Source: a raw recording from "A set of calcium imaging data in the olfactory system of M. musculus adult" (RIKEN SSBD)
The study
A collection of two-photon GCaMP recordings from olfactory sensory neurons and from mitral/tufted cell dendrites in the olfactory bulb of living adult mice. Series vary airflow rate, odor, dilution, and periodic versus continuous nasal airflow.

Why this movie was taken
It is one trial with guaiacol 1:1000 under periodic airflow, one artificial sniff per 0.6 s (odor, dilution and airflow inferred from labels and signals). The cells are inferred to be mitral/tufted dendrites in glomeruli; GCaMP variant and genotype are not recorded. Both panels show the same 509 x 24 µm strip, 0.66 µm per pixel. Top: fluorescence in gray, lightly smoothed, fixed contrast. Bottom: dF/F against the 47-52 s mean, 4 µm blur: black no change, red +30%, yellow +80%, white +150% or more, blue -25%, cyan -50%. Frames are 0.106 s apart, each the mean of 3 scans, covering 47.0-68.8 s of a 76 s recording. Odor onset near 54 s is only inferred from sampled trials; offset is not given. No motion or bleaching correction, detector offset not subtracted; strong signals can clip.

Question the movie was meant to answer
Does fluorescence along the strip change with sniffs or odor, and if so where and when?

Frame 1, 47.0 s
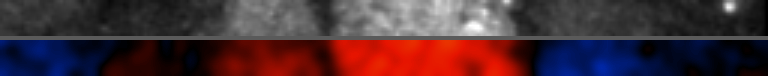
The strip crosses several glomeruli in the olfactory bulb of a living mouse. In each one, sensory axons that share a receptor type release glutamate onto the apical tufts of mitral and tufted cells, while local interneurons shape the input and output. GCaMP here probably reports calcium in those tufts, which enters through voltage-gated channels and NMDA receptors when the dendrites depolarize. Sensory neurons also follow the rhythm of airflow without odor, at least partly through mechanical sensitivity [PMC7378796], so a sniff can drive glomeruli in clean air. The trial asks how guaiacol, expected near 54 s, changes activity paced by one artificial sniff per 0.6 s.

Before that expected onset, the glomeruli are already in different states. A broad central territory, about 120 µm wide and probably one glomerulus, holds calcium signal about 30% above its own 47-52 s mean. A narrower neighbor, across a dim gap that is probably periglomerular tissue, is more weakly raised, while the dimmer territories on the far side of the central one and at the opposite end of the strip sit modestly below their means. The central tufts have probably been caught near the peak of a sniff response, but spontaneous bursting or tissue movement could look the same in one frame; recurrence every 0.6 s would favor sniff drive.

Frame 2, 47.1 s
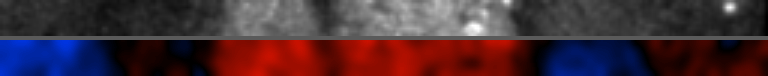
The central glomerulus is already losing calcium signal while its narrower neighbor is still gaining. In about 0.1 s, the central tufts fall from about 30% to just under 20% above their mean, and the neighbor climbs from about 15% to 20%. Opposite changes on either side of one gap argue against a shared brightness shift, and the bright spots in the central glomerulus hold their positions, so sideways slippage is small, though axial movement remains possible. The two groups of tufts may be at different phases of the same sniff response. In other mouse bulb recordings, glomeruli differ in the latency of their glutamate input within an inhalation [PMC8059884], and local inhibition may further shape mitral and tufted firing.

The dim territory at the neighbor's end of the strip sinks further, to about 15% below its mean. That could reflect falling calcium between sniffs or inhibition, but such weak fluorescence is noisy, and one interval cannot establish a rhythm.

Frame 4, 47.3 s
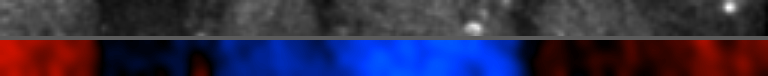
The central tufts are clearing calcium quickly while the outer glomeruli gain it, so activity has passed from one group to another within about 0.2 s. The central glomerulus goes from roughly 20% above its mean to 25-30% below, and its narrower neighbor follows later and less deeply. Input or firing there has probably paused, letting pumps and exchangers remove calcium; a fall this steep suggests a fast GCaMP variant.

The dim territory beyond the neighbor swings from about 20% below its mean to 20% above, mostly in the last 0.1 s, so its earlier low was probably a trough rather than lasting suppression. At the opposite end, tufts peak slightly sooner and already ease back. The bright spots stay in place, and these staggered reversals fit sniff responses with glomerulus-specific phases better than movement. Inhibition between glomeruli could also contribute. Central peak to low spans about half a 0.6 s sniff, but recurrence is still unshown.

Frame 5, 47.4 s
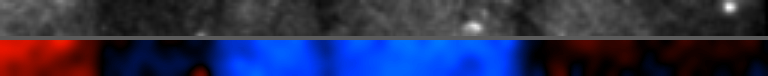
The narrow neighbor is now clearing its calcium as the central glomerulus did a moment earlier. Its tufts drop from roughly 15% to 25% below their mean, while the central tufts stay near 25-30% below and have almost stopped falling. The neighbor has thus trailed the central glomerulus in both its rise and its fall, by about one frame (0.1 s) or less. That is what one would expect if both follow the same sniff with different latencies, though whether the delay comes from sensory input or local inhibition cannot be told here. The central plateau probably means that calcium removal has nearly caught up with the pause in input.

The glomerulus at the neighbor's end of the strip holds near its high, a little under 20% above its mean, so its rapid rise has stopped and it is now almost opposite in phase to the central pair. The tufts at the other end relax toward baseline. The wide, weakly fluorescent stretch beside the neighbor barely changes, which argues against a shared brightness shift.

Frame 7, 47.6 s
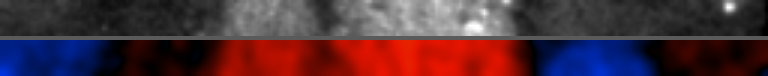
The central tufts have been driven again, about 0.6 s after their first high, so the recurrence that was missing is now visible once and matches one artificial sniff. Their calcium signal jumps from nearly 30% below the mean to about 20% above within 0.1 s, then climbs more slowly. A rise that steep suggests synchronized glutamate input and dendritic depolarization, probably from sensory axons responding to airflow.

The narrow neighbor trails again: it is still slightly below its mean when the central glomerulus has already risen, and reaches about 20% above 0.1 s later. The repeated lag points to a stable latency difference. Meanwhile the tufts beyond the neighbor fall from nearly 20% above to about 10% below, and those just past the central glomerulus also sink, keeping nearly opposite phases. Lateral inhibition or later input could explain this.

Small bright spots appear and vanish at the strip's edges, so slight tissue movement may contribute, although the isolated spot at the far end stays put.

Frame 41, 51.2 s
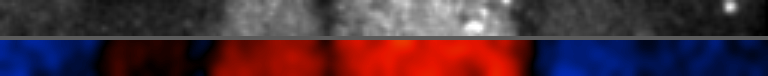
The glomeruli keep a steady sniff-locked rhythm, still before the expected odor. About 3.6 s later, or six sniffs, the central tufts are again about 25-30% above their mean, with similar amplitude and no visible build-up or fading. A spontaneous burst would be unlikely to keep time this well, so airflow-driven sensory input is now the stronger explanation.

The order within a sniff has also held. The central tufts jump from a little over 25% below their mean to more than 20% above in 0.1 s, and the neighbor follows by roughly half a frame to one frame, or 0.05-0.1 s. Their decline takes roughly 0.3 s, as expected if synchronized input loads calcium quickly and slower clearance and indicator unbinding follow. While this pair is low, the territory just past the central glomerulus peaks first, then the one at the opposite end of the strip. Their later peaks could reflect delayed input or rebound from inhibition. The dimmest stretch, around the isolated spot, wanders by about 10% with only a weak sniff rhythm.

The isolated spot holds its position to within a fraction of a micrometer, which argues against sniff-locked sideways movement. This stable cycle is the reference for judging guaiacol.

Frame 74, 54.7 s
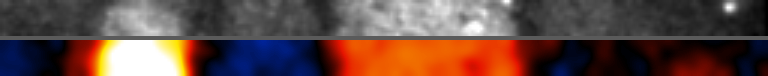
Guaiacol has probably reached the olfactory epithelium and recruited a glomerulus that clean-air sniffs left almost silent. The weakly fluorescent stretch beside the narrow neighbor was flat through the preceding sniff, changing by no more than about 5%. Its tufts then gain calcium by about 20% at 54.5 s, exceed 100% at 54.6 s, and by 54.7 s pass 150% across the core, 35-40 µm wide, of a territory of about 55 µm. The fluorescence itself, which does not clip there, puts the rise near 190%. Such a confined, steep rise suggests that sensory axons carrying a guaiacol-sensitive receptor released glutamate together, depolarizing the tufts. The low baseline magnifies the percentage, but the glomerulus also appears plainly in raw fluorescence, and the steady isolated spot argues against movement.

This glomerulus leads the central one by about 0.1 s, as expected for strong early input. The central tufts still follow their sniff rhythm but now reach 45-50% above their mean, against 25-30% before, perhaps from added odor input. The narrow neighbor remains below its mean; delay or inhibition is possible, but its usual lag makes this too early to judge.

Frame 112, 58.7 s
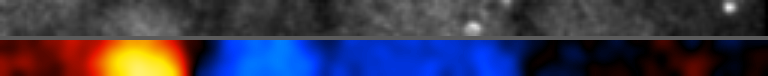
The recruited glomerulus now follows each sniff on top of a raised calcium level. Over the last cycle its tufts go from about 65% above their mean to about 190% and back to about 80%, so they do not return to their pre-odor level between sniffs. Guaiacol probably keeps driving its sensory axons while airflow times the release, and slow calcium clearance may help carry signal from one sniff into the next. About 4 s after onset the peaks, judged from the unclipped fluorescence, have barely faded. It still leads the central glomerulus by just under 0.1 s. The central tufts' boost, however, is already waning: their peaks slid from just over 50% in the first odor sniffs to just under 40%, perhaps through adaptation of their input.

The narrow neighbor between them keeps its rhythm at a lower level: its peak only reaches about its mean, against 20% above in clean air, and its trough deepens from about 25% to just over 30% below. Weaker sensory input and lateral inhibition both remain possible. Elsewhere, suppressed mitral and tufted calcium nearly always came with reduced glutamate input [PMC8059884], although another study with modeling supports inhibition between glomeruli [PMC11908152]. Bleaching is unlikely, because the central troughs stay shallower than before odor and the isolated spot does not dim.

The outer territories also change: the one at the neighbor's end no longer falls as far between its peaks, and the one just past the central glomerulus peaks lower, so both oscillate less.

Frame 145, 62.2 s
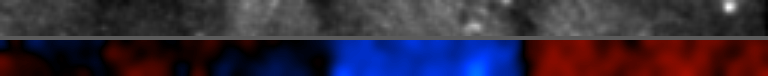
Guaiacol's drive has largely faded, probably because odor delivery ended, although adaptation of the sensory neurons would also weaken it. The recruited glomerulus kept peaks near 190% until about 60.1 s, then lost ground with each sniff, reaching about 115%, 60% and 35%, while its level between sniffs fell from about 60% to within 5% of its pre-odor mean. The sustained component has therefore nearly gone. A small early response remains, perhaps to lingering odorant, since brief transients after odor have been ascribed to incomplete clearance from the nose [PMC6597857]. It still leads the central glomerulus by about 0.1 s.

The narrow neighbor recovers as the recruited tufts quiet, peaking 25-30% above its mean, beyond its clean-air 20%. Release from lateral inhibition would explain this, but so would restored sensory input. It now rises together with the central tufts, so its earlier lag was not a fixed latency.

The central tufts peak at only 10-15%, below their clean-air level, while their trough stays near 30% below. Their input may have adapted. Small bright profiles inside this glomerulus dim by about a third, and the dim stretch around the isolated spot brightens by 15-20%. These could be local calcium changes, but a slight axial shift cannot be excluded. The outer glomeruli still alternate with the central pair, so sniff pacing persists.

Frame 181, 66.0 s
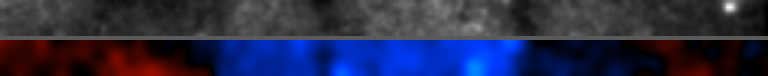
The recruited glomerulus has nearly fallen silent and is now beginning to respond to sniffs again. Its peaks sank to about 8-9% above the mean near 63-64.5 s, then climbed to nearly 20% by 66 s, each time falling back to the pre-odor level in between. The low stretch suggests that sensory input dropped as odorant cleared or the neurons adapted. Clearance alone would not make the response grow again, so recovery from adaptation with residual guaiacol, or heightened sensitivity to airflow, is possible. The small rise still begins while the central tufts are low, so the early timing survives at weak drive.

The pair beside it has only partly returned to its clean-air state. The narrow neighbor's peaks have eased from above 25% to 20-25%, close to the original 20%, but it still rises together with the central glomerulus instead of trailing. The central tufts reach only 10-12%, from troughs about 35% below, so they remain depressed. Opposite changes in the two glomeruli argue against shared bleaching. The bright profiles in the central glomerulus stay more than a third dimmer than before odor, while the surrounding tissue pattern remains largely matched. A lasting odor aftereffect on sensory input or local inhibition is plausible, though a slight axial shift is not excluded. Sniff pacing and the outer glomeruli's opposite phase persist.

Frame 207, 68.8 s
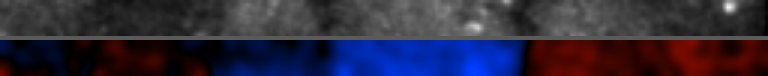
The glomeruli are drifting back toward their clean-air pattern while sniff pacing continues. The narrow neighbor now peaks about 15-20% above its mean, at or just below its original 20%, while the central tufts recover from about 12% to nearly 20%, still short of their clean-air 30%. The neighbor's old delay has partly returned: it climbs close behind the central tufts, by about 0.03 s on average, and in the last sniff stays near its peak as they start to fall. This partial reversal favors a fading odor aftereffect on input or local inhibition over steady axial drift, though sniff-to-sniff variation could contribute. The dimmed bright profiles in the central glomerulus also regain part of their signal.

The recruited glomerulus keeps responding to each sniff, now reaching about 25% and falling to baseline in between. It still leads the central tufts by just over 0.05 s, whereas its faint clean-air ripple, if not stray signal from its neighbors, slightly trailed them. The early timing resembles its guaiacol response, so lingering odorant acting on sensory neurons that are recovering from adaptation is possible; a lasting gain in airflow sensitivity would also fit. The outer glomeruli keep their opposite phase, so recovery remains glomerulus-specific.

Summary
In each glomerulus, sensory axons sharing a receptor type drive mitral and tufted tufts, and GCaMP probably reports the resulting dendritic calcium. From 47.0 s, before odor, the central glomerulus cycles every 0.6 s between about 30% above and 30% below its mean. Its narrow neighbor trails by about 0.06 s, and the outer glomeruli run nearly opposite, so airflow alone probably paces input. Near 54.5 s, guaiacol probably recruits a previously quiet glomerulus: its calcium rises to about 190% within 0.3 s. This drive persists for about 6 s, peaking with each sniff over a raised floor and barely fading. Meanwhile the central peaks jump to about 50% and slide to 40%, the narrow neighbor is lowered, and the outer glomeruli oscillate less. The large response collapses after 60.5 s, probably because odor delivery ended, and is nearly gone by 63 s. The neighbor briefly overshoots its clean-air peak, while the central tufts fall well below theirs. By 68.8 s both are returning toward their earlier pattern, but the recruited glomerulus has regained small sniff responses.

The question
Yes. Sniff-locked change is clear: the central tufts are high at 47.0 s, low at 47.4 s, and high again at 47.6 and 51.2 s, while most other glomeruli follow their own phases; the dim stretch around the isolated spot is only weakly locked. Odor-related change is also clear in one glomerulus about 55 µm wide, beside the narrow neighbor, from about 54.5 to 61 s. Changes in the central pair are smaller. A second trial with the same label repeats the onset, the collapse and the opposite changes in the pair, so these are unlikely to be chance. The answer is clear for where and when, but only partial for cause: odor timing is inferred, there is no blank, and slight axial movement is not excluded. Sensory input and local inhibition cannot be separated.

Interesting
1. The recruited glomerulus nearly falls silent at about 63-64.5 s, with peaks of 8-9%, then regains sniff-locked responses of about 25% by 68.8 s, although it showed no more than about 5% before odor. The second trial starts quiet and shows the same regrowth. The regrown response leads the central tufts, as the guaiacol response did. It could mean recovery from adaptation with lingering guaiacol, or heightened airflow sensitivity. The regrowth is well supported, its cause is not. Test with blank trials, longer recordings and measured odor concentration.

2. The narrow neighbor is lowered during guaiacol, then overshoots to 25-30% and temporarily loses its lag. Inhibition followed by release is plausible, but only with low to moderate confidence, because in other recordings suppressed tuft calcium nearly always came with suppressed glutamate input [PMC8059884]. Test by imaging glutamate or sensory axon terminals in the same glomerulus, and by silencing periglomerular interneurons.

3. The outer glomeruli at the neighbor's end and just past the central one keep a nearly opposite sniff phase throughout, peaking about 0.3-0.4 s after the central tufts. The phase difference is well supported; delayed input, inhibition or some axial movement could explain it. Test by changing sniff rate, since a fixed delay and a fixed phase predict different shifts, with a calcium-insensitive marker to check movement.

